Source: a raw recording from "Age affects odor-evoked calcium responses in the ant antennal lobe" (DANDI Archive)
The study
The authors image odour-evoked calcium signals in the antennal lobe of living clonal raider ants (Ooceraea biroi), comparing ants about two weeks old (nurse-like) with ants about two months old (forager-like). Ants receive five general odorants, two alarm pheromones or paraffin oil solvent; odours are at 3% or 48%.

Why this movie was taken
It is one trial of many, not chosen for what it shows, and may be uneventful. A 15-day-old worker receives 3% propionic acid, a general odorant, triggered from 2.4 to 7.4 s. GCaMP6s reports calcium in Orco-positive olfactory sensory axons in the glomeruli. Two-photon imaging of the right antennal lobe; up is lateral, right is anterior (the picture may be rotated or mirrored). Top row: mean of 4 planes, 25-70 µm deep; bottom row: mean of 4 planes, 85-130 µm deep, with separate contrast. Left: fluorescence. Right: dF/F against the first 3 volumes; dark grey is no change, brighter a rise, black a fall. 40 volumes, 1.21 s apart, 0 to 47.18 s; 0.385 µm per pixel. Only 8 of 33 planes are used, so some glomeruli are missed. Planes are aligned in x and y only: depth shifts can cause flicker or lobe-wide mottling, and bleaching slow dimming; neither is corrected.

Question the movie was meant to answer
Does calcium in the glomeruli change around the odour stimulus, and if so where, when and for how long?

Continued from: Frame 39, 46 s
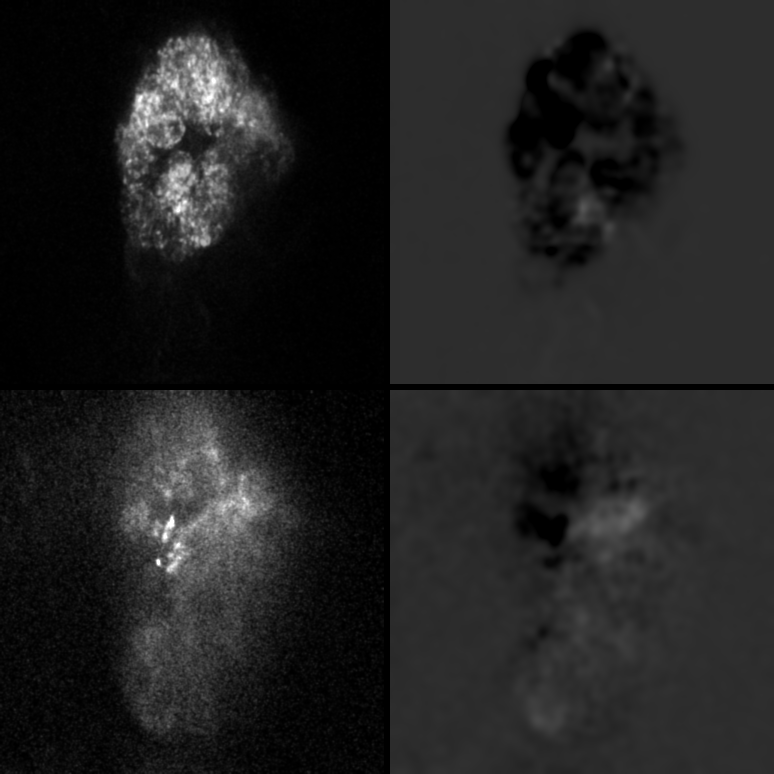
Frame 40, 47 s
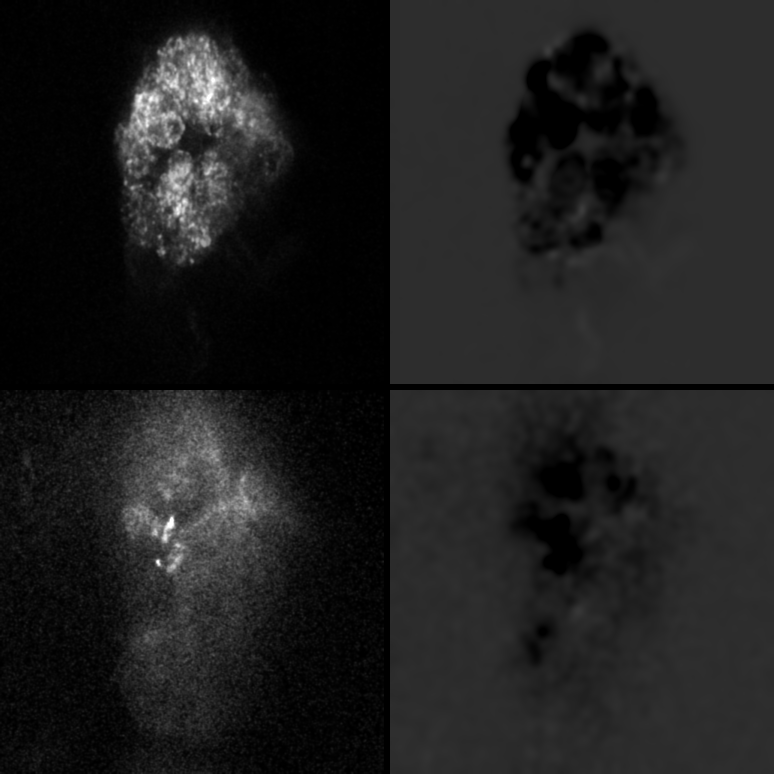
The lobe makes another depth shift as the recording ends, almost 40 s after the valve closed, and the gains seen at 46 s do not last. Within one volume the deep anterior strand falls back to about baseline and its raw outline blurs. The rounded medial-posterior area loses both its rise and its sharp border, which supports newly focused neuropil over the spontaneous firing I considered. Losses around the intense axon profiles spread, and small dark spots appear in the anterior-lateral neuropil. GCaMP6s decay after a burst could lower the strand signal, but would not blur anatomy.

In the shallow planes, the central-medial rise shrinks to a faint streak, anterior glomeruli darken, and a curved strand medial to the lobe becomes clearer, again suggesting displacement.

Overall, this trial shows no convincing, sustained propionic acid response in the sampled Orco-positive axons. Motion could hide a weak one, unsampled glomeruli could have responded, and Orco-independent acid sensing is not tested here.

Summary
Orco-positive sensory neurons carry odour information from the antenna into glomeruli. Spikes let calcium enter their terminals, driving transmitter release onto projection neurons and local interneurons, and GCaMP6s reports that input. At 0 s the shallow glomeruli start slightly high, and anterior-lateral ones fall by about 2.4 s, too early for odour to cause it. During the pulse, deep neuropil along an anterior strand rises 10-20%, a central-medial group peaks near 6 s, and a compact deep profile brightens from 7 to 12 s. All three rise again later without odour. From about 8 s the posterior-lateral glomeruli dim, reaching about 35% below baseline near 16 s and staying about 25% down. A compact lateral spot rises from 8 s, holds near 30% and fades by about 40 s. Anterior-lateral glomeruli recover by 41-44 s. Outlines, axon strands and strands outside the lobe change repeatedly, so parts of the lobe probably move in depth, driven perhaps by muscle or haemolymph pumping. Bleaching, spontaneous firing and reduced calcium may contribute.

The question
This movie answers only partly: it argues against a strong, outlined calcium rise in the sampled glomeruli but cannot settle a weak response or inhibition. The deep anterior strand (4-8 s) and central-medial group (peak near 6 s) have the best timing, but both recur with tissue movement up to 46 s. In the same ant's second propionic acid trial, the strand rise begins by 2.4 s and is gone by 5 s, and the lateral spot falls. The posterior-lateral loss does recur in that trial, but also with isopropanol in this ant, so it is not specific to propionic acid; movement, bleaching or a general drop in tonic calcium could cause it, and no solvent trial was compared. The reporter can show large rises here: in the isopropanol trial, anterior-lateral glomeruli more than doubled in brightness from about 28 s, long after the odour. In another ant, an alarm pheromone lit a deep glomerulus of fixed outline; nothing similar happens here. Unsampled glomeruli and Orco-independent acid sensing remain untested.

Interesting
1. Some glomeruli near the dark centre have brighter rims than interiors (0, 34 and 47 s). Orco axons may terminate mainly in an outer shell, as stained sensory axons do in honeybees [PMC4148592], leaving the core to other neurons. Confidence is moderate, since focus alters the outlines. Confocal staining of sensory axons, projection neurons and synapses would test this.

2. Compact, very bright profiles persist deep in the lobe near a posterior glomerulus, but their brightest area shrinks to about a quarter by the end. They could be axon bundles, calcium-loaded damaged axons or autofluorescent material; fading could be bleaching or displacement. Confidence in their identity is low. Spectral imaging, GCaMP-negative ants and a structural axon label would distinguish these.

3. Curved strands outside the lobe appear repeatedly (5-11, 24, 29-31, 35, 42 and 47 s), mostly when the central-medial rise is narrow or weak. They are probably tracheae or nerve fibres brought into focus by movement. Confidence is moderate for movement, low for identity and cause. Faster volumetric imaging with a calcium-insensitive marker, alongside video of antennae and mouthparts, could reveal whether muscles or haemolymph pumping drive it; solvent trials would show whether odour alters it.

